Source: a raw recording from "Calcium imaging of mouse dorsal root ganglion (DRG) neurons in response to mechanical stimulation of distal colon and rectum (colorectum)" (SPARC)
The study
Colorectum, spinal nerves and dorsal root ganglia (DRGs, T12 to S1) were removed from mice still connected and kept in warm Krebs solution. The authors imaged ganglia during colorectal distension, mucosal shear and then chemical stimuli, to characterise the afferents and map where they lie.

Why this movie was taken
It is one of many recordings surveying ganglia and stimuli, not chosen for its content. It shows the L6 ganglion of a male mouse (14.5 weeks, saline group); the file name indicates mucosal shear, fluid flow along the colorectal lining. VGLUT2 sensory neurons express GCaMP6f, brighter when calcium rises; only a small share serve the colon. Top: widefield fluorescence, reduced. Bottom: same field aligned, each spot's rise over baseline relative to its surroundings (black none, white 4%), lightly smoothed. It hides field-wide changes; focus shifts, movement or debris can light it up, and rings or crescents are probably dust. 172 frames, one in 14 of 2400, span 0 to 39.9 s, so brief events can be missed. The record's frame rate and pixel size do not fit this file; stimulus onset and scale are not recorded.

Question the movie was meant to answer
Does any neuron in this ganglion change its calcium signal during mucosal shear, and if so where and when?

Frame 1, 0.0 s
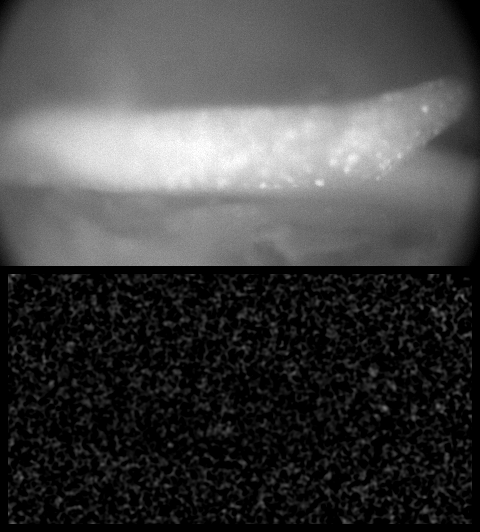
The L6 dorsal root ganglion houses the cell bodies of sensory neurons whose single axon splits, one branch running to peripheral tissue and the other to the spinal cord. Individual somata stand out as bright round spots toward the tapered end and along one margin; elsewhere GCaMP6f fluorescence from overlapping, out-of-focus cells and probably axons merges into a haze.

In a colonic afferent, fluid shear should deform the endings in the gut wall, open mechanically gated channels and fire action potentials. These travel along the nerve to the ganglion, and when they invade the soma, voltage-gated calcium channels open and GCaMP6f brightens, typically quickly, then fades over a second or so as calcium is pumped out or buffered. Most neurons here serve skin, muscle or other organs, so even an effective stimulus should recruit only a few scattered cells.

At this moment the ganglion appears quiet. The brightest somata need not be active, since steady brightness also depends on reporter level and depth. The rise map shows mostly noise of similar grain inside and outside the ganglion, and its few faint spots near the tapered end are too weak to call responses. Whether shear has begun is unknown.

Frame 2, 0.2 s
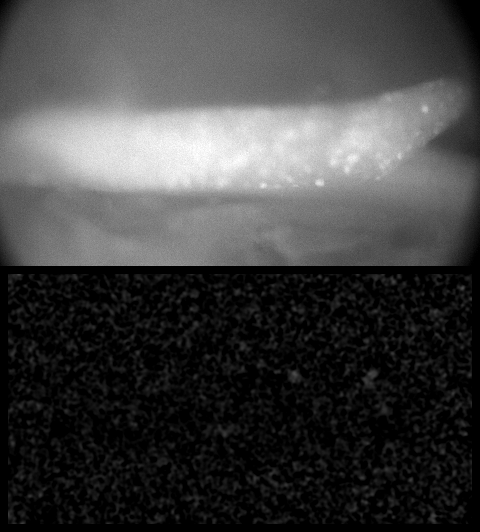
The ganglion still shows no strong sensory response. Two faint patches of raised GCaMP6f signal now stand out slightly from the noise, both near the margin opposite the row of bright somata: one at the very edge in mid-ganglion, the other nearer the tapered end, where a weaker patch was already present at 0.0 s. Each reaches only about 1% above its surroundings, and no distinct soma is resolved beneath it.

The mid-ganglion patch probably comes from an out-of-focus neuron whose light is spread and diluted, because recordings of this ganglion at other focal planes show a soma at this spot brightening by several percent during shear and distension. No such cell is known for the patch nearer the tapered end, which stays ambiguous. A tissue shift explains either poorly, since marginal somata keep their position and sharpness between these frames. A firing neuron should keep brightening at a fixed place and then decay. The brightest somata show no rise, consistent with steady reporter fluorescence rather than firing.

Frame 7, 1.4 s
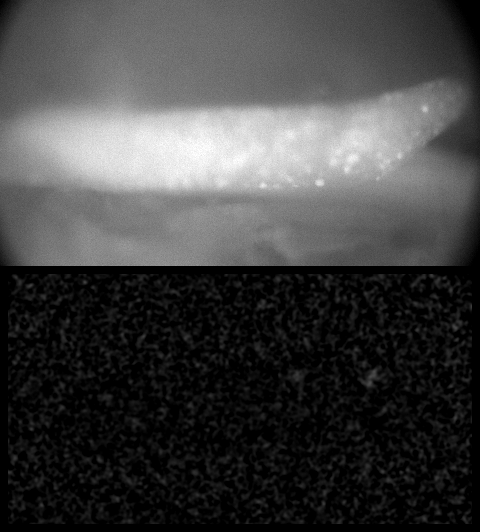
The ganglion still shows no identifiable shear response: no resolved soma brightens, and the two weak GCaMP6f patches at the margin opposite the bright row only come and go at about 1% or less. The patch nearer the tapered end fades by 0.7 to 0.9 s and returns at 1.2 to 1.4 s. The mid-ganglion one lasts to about 0.7 s, weakens at 0.9 to 1.2 s and is back at 1.4 s.

Because both return to the same places, pure camera noise is a less likely explanation, but neither builds up as calcium would in a neuron firing a sustained train. Out-of-focus neurons firing an occasional spike or short burst could give such brief, diluted signals, and this is the likelier reading for the mid-ganglion site. Movement fits less well: the ganglion drifts by only a small fraction of a soma-width, too little to brighten these smooth areas by 1%. Longer, larger rises confined to a cell-sized spot would be needed to establish firing.

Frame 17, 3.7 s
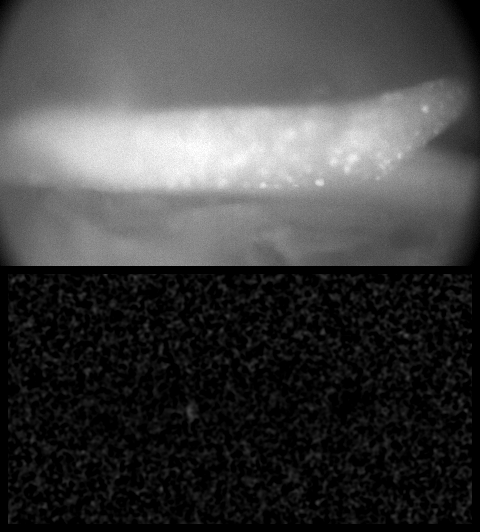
One patch in the thick, hazy middle of the ganglion may now be starting a calcium rise, the first candidate that behaves a little like nerve cell activity. The GCaMP6f signal there is barely above noise at 3.0 s, clearer at 3.3 s and distinct at 3.7 s, in one fixed place but spread wider than a single soma. It is under about 1%, as expected if the source is out of focus and its light is diluted. Recordings of this ganglion at other focal planes resolve a small cluster of responsive somata at this spot, so one or more of them are probably firing faster than calcium is cleared. Whether it grows or decays will decide.

Of the two margin patches, the mid-ganglion one is strongest at about 1.6 s, then fades by 2.3 s with only a weak flicker near 3 s, as a brief neuronal transient might. The one nearer the tapered end fades by about 2.6 s, with a dark area beside it from 1.9 s, which leaves a slight local shift open for that patch. The bright somata stay steady.

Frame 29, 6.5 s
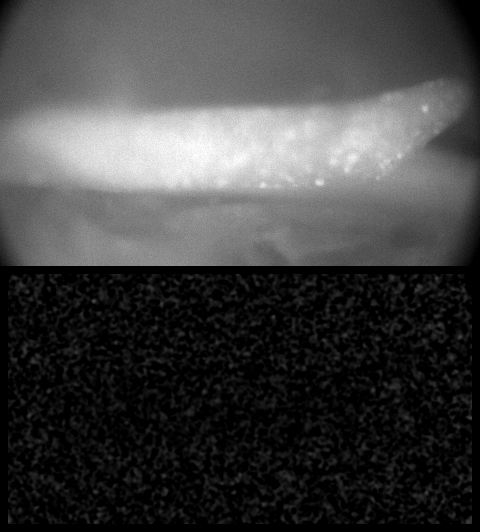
The candidate in the hazy middle of the ganglion completes a small rise and fall. GCaMP6f there is strongest at about 4.0 to 4.7 s, slightly weaker to 5.4 s and gone by 6.1 s. Short bursts in one or more out-of-focus neurons probably loaded their somata with calcium, which pumps and buffers then cleared once firing stopped. The slow climb over about a second suggests several spikes rather than one. The rise stays under about 1%, and no soma is resolved there.

A second kind of signal appears about one soma-width from the brightest soma of the marginal row: a tiny round spot flickers at 3.3 to 3.5 s, peaks at about 1.4% at 4.7 s and fades within half a second, with a weaker return near 6 s. It may be a small neuron giving one or two spikes at a time. It has no dark flank, the bright soma beside it does not change, and the focus is steady, so a shift is a poor explanation; only repetition can separate it from noise. Without a stimulus time neither signal can be tied to shear.

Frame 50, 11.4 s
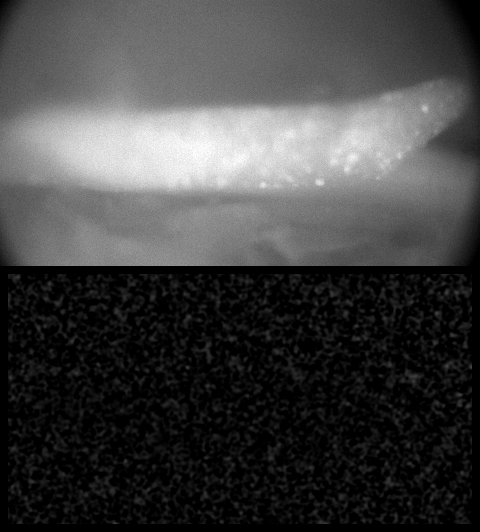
The candidate in the hazy middle of the ganglion is probably active a second time. A faint, loose patch of raised GCaMP6f signal appears there from about 7.5 s, is clearest at 8.4 to 9.3 s and sinks back toward the noise by 10.7 s, at the same place as the earlier rise. Further bursts in out-of-focus neurons could do this, with calcium again loading the somata and then being cleared. It stays at or under about 1%, with no soma resolved.

The tiny spot beside the brightest marginal soma returns twice, at 7.5 s and again at 10.0 s, each time to about 1.3% and for only about half a second. Repeated brief transients at one point now favour a small neuron firing single spikes or pairs every 2.5 to 3 s over chance noise. The mid-ganglion margin patch also returns, building from about 10 s to a weak peak at 11.0 s and fading by 11.4 s. The somata beside these sites stay steady, so a common shift is unlikely. No neuron yet shows a large, sustained response.

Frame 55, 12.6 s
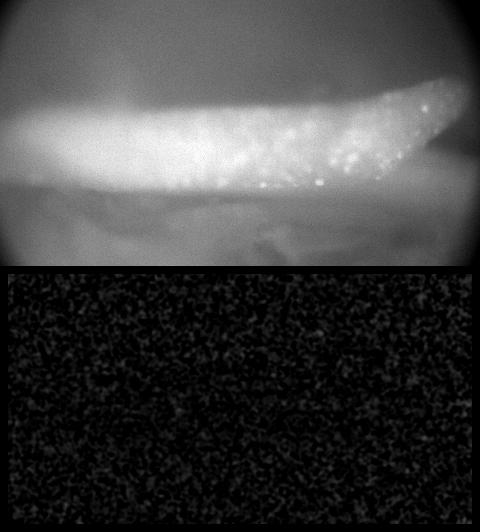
The candidate in the hazy middle of the ganglion may be giving a third weak calcium rise. A loose patch of raised GCaMP6f signal appears at the same place at 11.9 to 12.1 s, is clearest at 12.4 s and is already weaker by 12.6 s. A few spikes in the out-of-focus cells there probably let in a little calcium that was soon cleared. The rises recur about 3.5 to 4.5 s apart, as recurring short bursts would; the ganglion's position shows no matching rhythm.

A tiny spot of similar strength lights up at 12.4 and 12.6 s in the surroundings beyond the ganglion's edge, where no somata are seen. Signals this small therefore need no firing neuron, so this latest rise counts mainly because it returns to the same place. The weak patch near the tapered tip only flickers, and the brightest somata are unchanged. No neuron shows a clear shear response.

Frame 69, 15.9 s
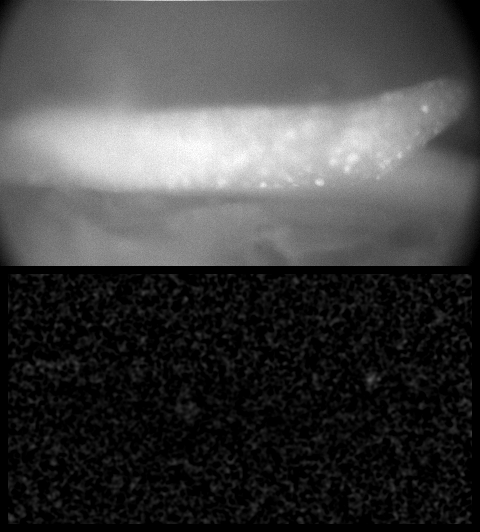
A second candidate neuron may be appearing just inside the margin opposite the bright row, toward the tapered end and close to, perhaps at, the earlier margin patch. Its GCaMP6f signal is faint at 13.8 to 14.2 s, lost by 14.7 s, then returns to the same place at 15.6 to 15.9 s at slightly more than 1%. If this is a cell, a few new spikes have probably let calcium into its soma; only a sustained rise followed by decay would favour that.

The tiny spot beside the brightest marginal soma gives another brief transient, at 12.8 to 13.1 s and about 1.1%, keeping up its run of short, isolated rises and strengthening the case for a small neuron there. The hazy-middle candidate also glimmers at about 13.5 to 13.8 s and near 14.7 s, and again, weakly, at 15.9 s. At 15.9 s a very faint diffuse rise follows the ganglion's blurred edge at its thick end, but it is no stronger than noise elsewhere, and the tissue does not visibly shift, so movement is not the likelier cause. No convincing shear response is visible.

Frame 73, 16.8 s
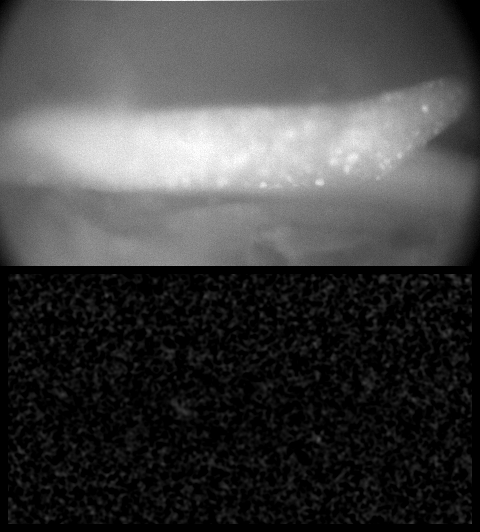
The second candidate neuron, just inside the margin opposite the bright row, completes a brief rise and fall that is closer to a calcium transient than its earlier flickers. Its GCaMP6f signal peaks at about 1.6% at 16.1 s, is still clear at 16.3 s, weakens at 16.6 s and nearly vanishes by 16.8 s. If this is a cell, one or a few spikes probably let calcium into the soma, and buffers and pumps then lowered it within about half a second. Its outline is elongated and no soma is resolved there, so its identity stays open.

The tiny spot beside the brightest marginal soma returns from 16.1 s and holds about 1.2% through 16.8 s, longer than before, as a short run of spikes would. In the tapered end a very faint rise starts near the bright-row margin at 16.6 to 16.8 s. A faint speck beyond the ganglion's edge at 16.1 to 16.3 s shows how strong noise alone can be, but somata near these sites keep their sharpness, so movement is a poor common cause. The hazy-middle candidate stays weak and loose. With no onset time, none can be tied to shear.

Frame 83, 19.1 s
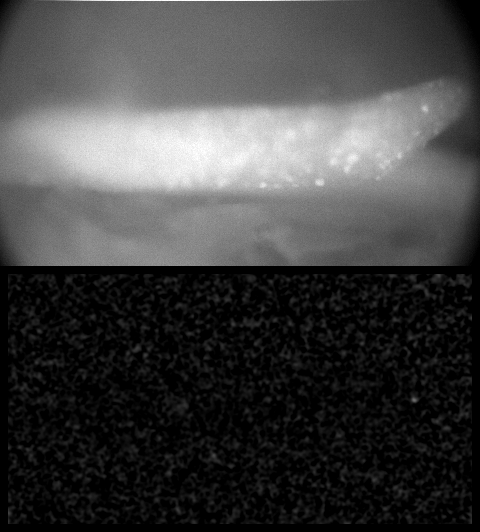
A third candidate neuron appears in the tapered end, near the margin on the bright-row side, and it is the first to lie on a visible small soma. Its GCaMP6f signal strengthens from 16.8 s to about 1.4% at 17.3 to 17.5 s, falls almost to noise by 18.2 to 18.4 s, then climbs again to about 1.7% at 19.1 s. A few spikes probably let calcium in, pumps and buffers cleared it within a second, and firing has now resumed.

Refocusing is an unlikely cause, because neighbouring marginal somata change brightness by no more than about half a percent in either direction over this time. The hazy-middle candidate is near its strongest at 16.8 to 18.0 s, dips at 18.2 to 18.4 s and is partly back at 19.1 s. This roughly shared dip could reflect a common input, or chance. The tiny spot beside the brightest marginal soma gives one more brief rise at 18.0 s. The second candidate does not return, and no shear response is established.

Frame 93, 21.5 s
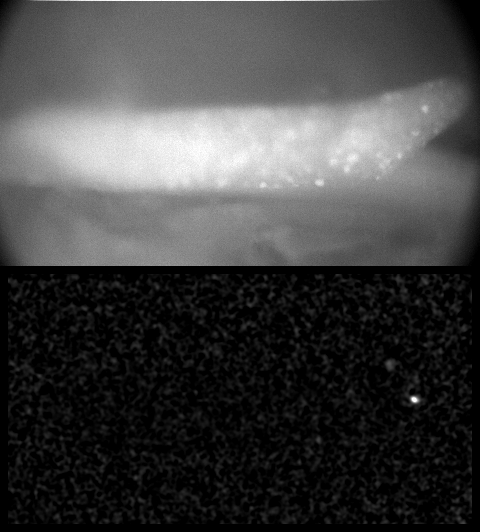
The third candidate, a small soma in the tapered end near the bright-row margin, now gives the first convincing neuronal calcium rise. Its GCaMP6f signal climbs in the same compact spot from 19.1 s, passes the earlier candidates by 19.6 s and reaches the map's 4% ceiling at its centre by about 20.1 s. The soma itself brightens in fluorescence, from about 2% above its earlier level relative to its surroundings at 19.1 s to about 6.5% at 21.5 s. Sustained firing is probably letting calcium in faster than pumps and buffers clear it, so it accumulates over two seconds. Its marginal neighbours do not brighten with it, which argues against movement.

A fainter, broader patch peaks at about 1% at 21.5 s near the opposite margin, after a weaker rise near 20.1 s. It lies two to three soma-widths from the second candidate, at a site where other recordings of this ganglion show a neuron brightening clearly during distension and shear, so it probably reflects weak firing of that cell. The tiny spot beside the brightest marginal soma also returns at 21.5 s. Without an onset time, none of these can be attributed to shear.

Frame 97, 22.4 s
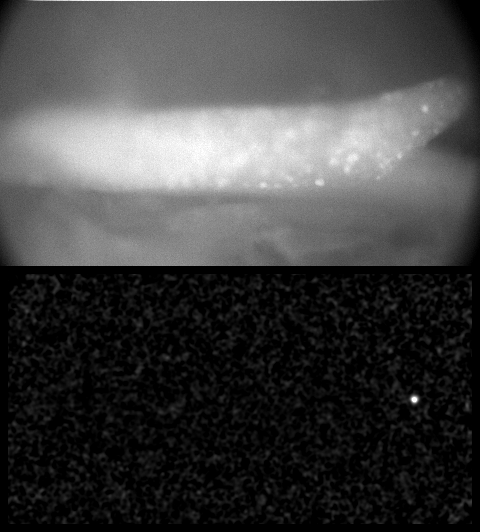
The third candidate, the small soma near the bright-row margin of the tapered end, is still holding high calcium, as expected if its neuron keeps firing. Its GCaMP6f rise saturates the map, but its fluorescence relative to its surroundings still edges up, from about 6.5% at 21.5 s to about 7% at 22.4 s, so the fast climb is giving way to a plateau. Entry through voltage-gated channels is probably coming into balance with pumping and buffering.

The signal stays in one place and becomes rounder, like the soma beneath it, while neighbouring somata keep a steady brightness, so movement is no longer a serious alternative.

The broad patch near the opposite margin fades through 21.9 s and is nearly gone by 22.4 s without building. A new faint spot appears at the margin near the tapered tip, on a dim small soma. It reaches about 1.5% at 21.7 to 21.9 s and is weaker but still present at 22.4 s, as a spike or two might produce. The active neuron's link to shear remains unknown.

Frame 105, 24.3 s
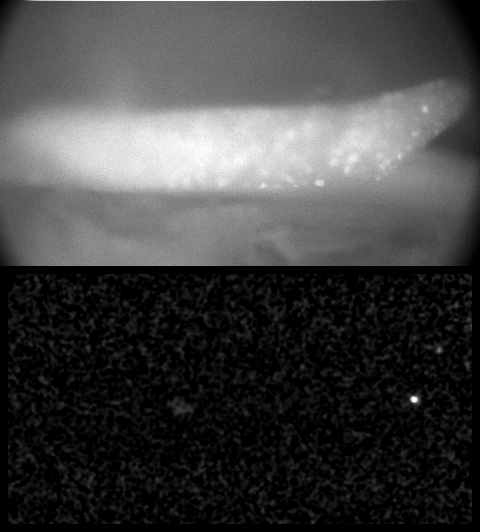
The small soma near the bright-row margin of the tapered end is still loaded with calcium, so its neuron is probably still firing. Its GCaMP6f rise has saturated the map for about four seconds in the same soma-sized spot. In fluorescence it peaks at nearly 8% relative to its surroundings at about 22.9 s and then stays near 7%, a true plateau. A single brief burst would have begun to fade by now.

The site near the tapered tip, just inside the opposite margin, now becomes a fourth candidate neuron. After its weak start at 21.7 to 21.9 s the signal climbs from 22.6 s to nearly 3% at 23.6 s, falls to about 2% by 24.0 to 24.3 s and stays on one dim, small soma, as a burst followed by partial clearance would look. The field shifts very slightly at about 23.8 s, after this rise, and such a shift would change the site by only a fraction of a percent.

The hazy-middle candidate returns from 22.6 s and reaches its strongest level, still under 1% on average, at about 24.0 s, in a loose patch several somata wide, as light from out-of-focus cells would be. Shear timing remains unknown.

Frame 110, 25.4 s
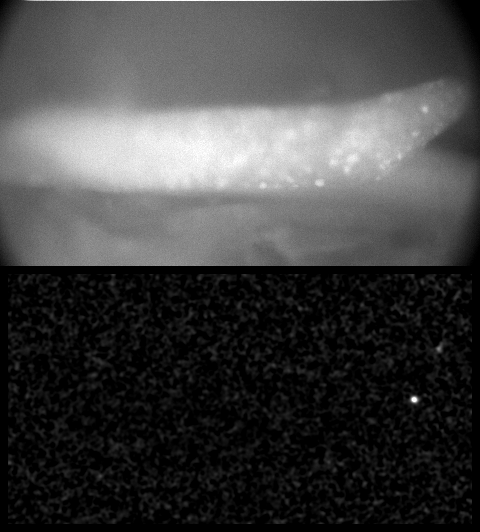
The small soma near the bright-row margin of the tapered end still holds high calcium, about five seconds after its signal first saturated the map, so its neuron is probably still firing. Its GCaMP6f spot stays fixed, and its fluorescence keeps a plateau at roughly 6 to 7% relative to its surroundings, with no decay yet.

The fourth candidate, near the tapered tip, gives a second peak of nearly 3% at 24.7 s, dips to about 1.8% at 25.2 s and is rising again at 25.4 s. Peaks separated by about a second, on a level that does not return to rest, fit repeated short bursts whose calcium partly sums. At the dip the spot looks briefly like a short streak, but it remains centred on the same dim soma, so a second neuron can be called responsive with fair confidence.

The hazy-middle candidate's loose patch fades from 24.5 s and is gone by about 25.2 s while the active soma is unchanged, so the two do not share one time course.

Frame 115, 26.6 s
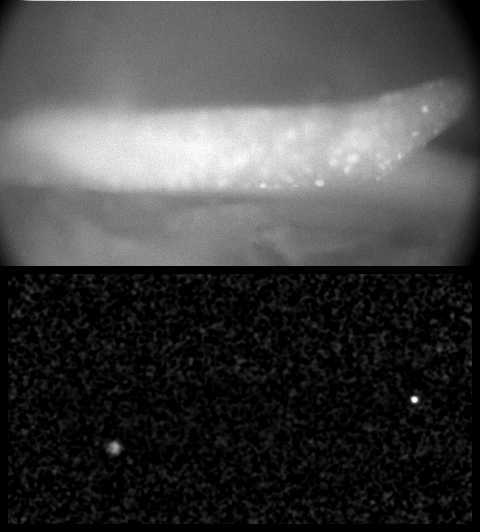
A fifth candidate neuron is now loading with calcium in the thick end, just inside the margin on the bright-row side, far from the active soma. Its GCaMP6f signal is barely there at 25.4 to 25.7 s, clear by 25.9 s and climbs at one fixed place to roughly 2.6% by 26.6 s. Spikes are probably letting calcium in faster than it is cleared. No soma is resolved there and the spot is broader than the active soma's, as expected from an out-of-focus cell whose true rise is diluted by haze. Edge movement contributes little, since the tissue shifts too slightly to brighten this smooth area and the neighbouring margin does not light up with it.

The fourth candidate, near the tapered tip, gives a third peak of about 2.7% at 25.9 s and falls to about 1.3% by 26.6 s, still above noise, continuing its run of short bursts about a second apart. The small active soma stays on its plateau, so these three sites follow separate time courses. Whether shear recruited any of them remains unknown.

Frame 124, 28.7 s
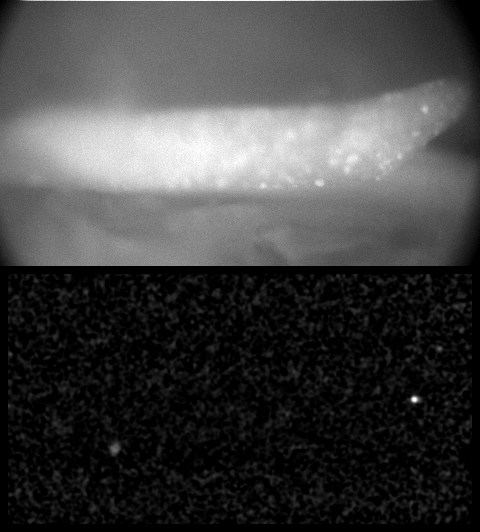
The fifth candidate, in the thick end, now behaves like a neuron that fired a burst and is recovering. Its GCaMP6f signal peaks at about 26.8 to 27.1 s, then falls gradually at the same place to roughly 60% of its peak by 28.7 s. It rose over about a second but is still elevated more than 1.5 s into its decline, as expected if spikes load the soma quickly and calcium is cleared more slowly once firing stops or slackens. Decay in place makes it another convincing responder, although no soma is resolved beneath it.

The small soma in the tapered end is beginning to lose calcium. The map is still saturated, but the soma's fluorescence falls from about 7% relative to its surroundings at 27.3 s to about 5% at 28.7 s, so its neuron has probably slowed its firing after a plateau of some six seconds. The fourth candidate, near the tapered tip, falls to about 1% by 27.5 s and then gives one more clear transient, to nearly 2% at 28.2 s. Without an onset time, none of these responders can be assigned to shear.

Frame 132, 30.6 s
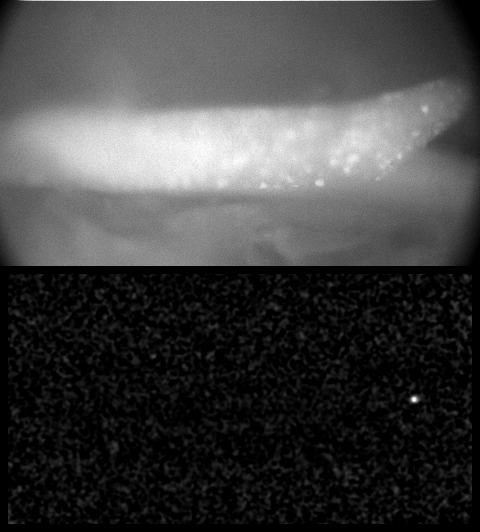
The fifth candidate, in the thick end, is still clearing its calcium load. Its GCaMP6f signal shrinks in place from about 1.7% at 28.7 s to about 0.9% at 30.6 s, roughly a quarter to a third of its peak, so the decline has already lasted more than three seconds. A return to baseline within 1 to 2 s is usual for GCaMP6f in these somata [PMC6513768], so a few late spikes probably slow the fall, although clearance rates differ between neurons. Movement would more likely make the signal jump or return.

The small soma in the tapered end keeps emptying, but unevenly. Its centre still saturates the map, while its fluorescence dips to about 4% relative to its surroundings at 29.9 s and recovers to about 5% by 30.6 s, below the earlier plateau of 6 to 7%. Firing at a lower, irregular rate would partly offset clearance in this way. The fourth candidate's last transient is gone by about 29.6 s, ending roughly eight seconds of repeated activity, and no new neuron joins.

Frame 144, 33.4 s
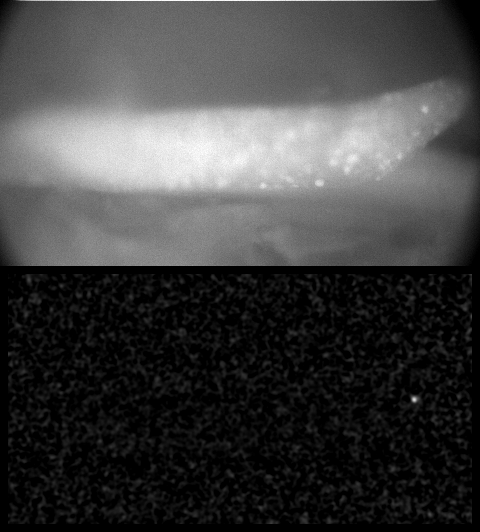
The small soma in the tapered end continues to shed calcium in steps, so its neuron is probably firing less and less often. Its fluorescence relative to its surroundings falls from about 5% at 30.8 s to a little over 4% at 31.5 s, recovers to nearly 5% at 32.2 s and drops below 4% by 33.4 s. The GCaMP6f spot in the map leaves its 4% ceiling only now, from about 32.7 s, although the decline was already under way. Pumping and buffering outpace entry through voltage-gated channels, with each small recovery probably marking a few late spikes.

The decline occurs without displacement, which again argues against movement. The fifth candidate fades to noise by about 32.5 s, closing a transient of about seven seconds. Ganglion and bath dim together by about 2% toward 33.1 s, which is probably an illumination change rather than neuronal. No other neuron joins. Whether the slowing follows the end of shear or adaptation to it cannot be told without stimulus times.

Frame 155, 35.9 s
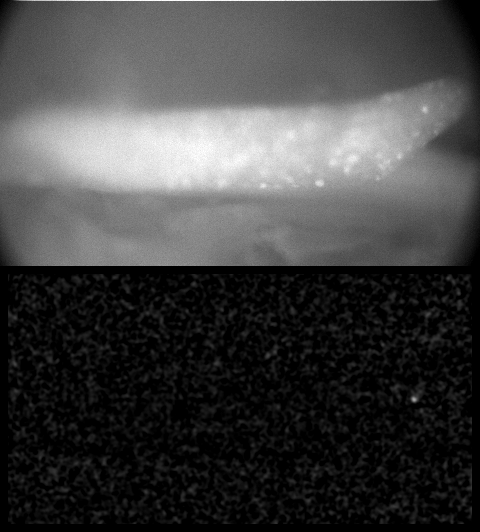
The small soma in the tapered end is emptying its calcium only slowly and unevenly, so its neuron is probably still firing at a reduced or irregular rate. Its GCaMP6f signal in the map slips from about 3% at 33.4 to 33.8 s to roughly 2.6% by 34.3 to 34.5 s, recovers to about 3.7% at 35.5 s and is back to about 2.5% at 35.9 s. Single spikes in these somata normally clear within 1 to 2 s [PMC6513768], so a decline spread over many seconds implies that residual spikes offset part of the clearance.

The 35.5 s rebound is probably a few extra spikes, since neighbouring somata and the ganglion's position stay steady. A faint bulge sits on one side of the spot at 35.0 to 35.7 s, and by 35.9 s a weak streak extends from it away from the margin, the first hint of a second source or of slight blurring. No other neuron joins clearly, and the relation to shear remains unknown.

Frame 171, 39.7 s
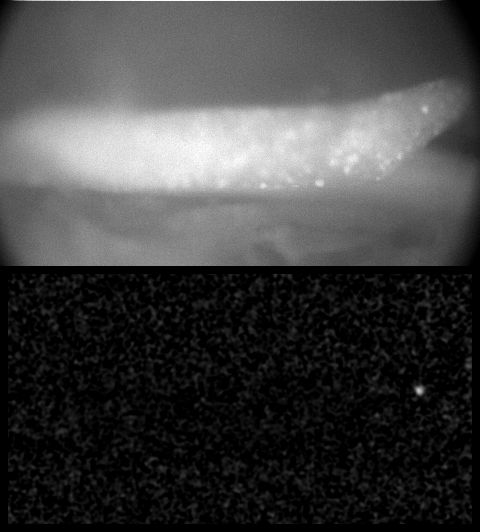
The small soma in the tapered end has cleared its long calcium load, so its neuron has probably stopped firing or nearly so, while a new signal rises about one soma-width away. The old GCaMP6f spot weakens in place from 36.6 s, is about 1.5% at 37.6 to 38.0 s and leaves only a trace by 39.0 s, ending a response of about 20 s. The new spot, farther from the margin, first rises weakly to about 1.2% at 36.2 to 37.1 s and fades by 37.8 s. It returns at 2.4% at 38.5 s, dips at 39.2 s and reaches about 3% at 39.7 s.

Both sites are visible at 36.2 to 38.5 s, and nearby somata neither shift nor sharpen to match, so this is probably a sixth candidate, a neighbour whose successive short bursts grow stronger. A faint brightening at the tapered tip's edge at 39.7 s follows no soma and does not affect this reading.

Three neurons have therefore responded convincingly: this small soma, the one near the tapered tip and the one in the thick end. A probable fourth is unfinished; shear remains an unproven cause.

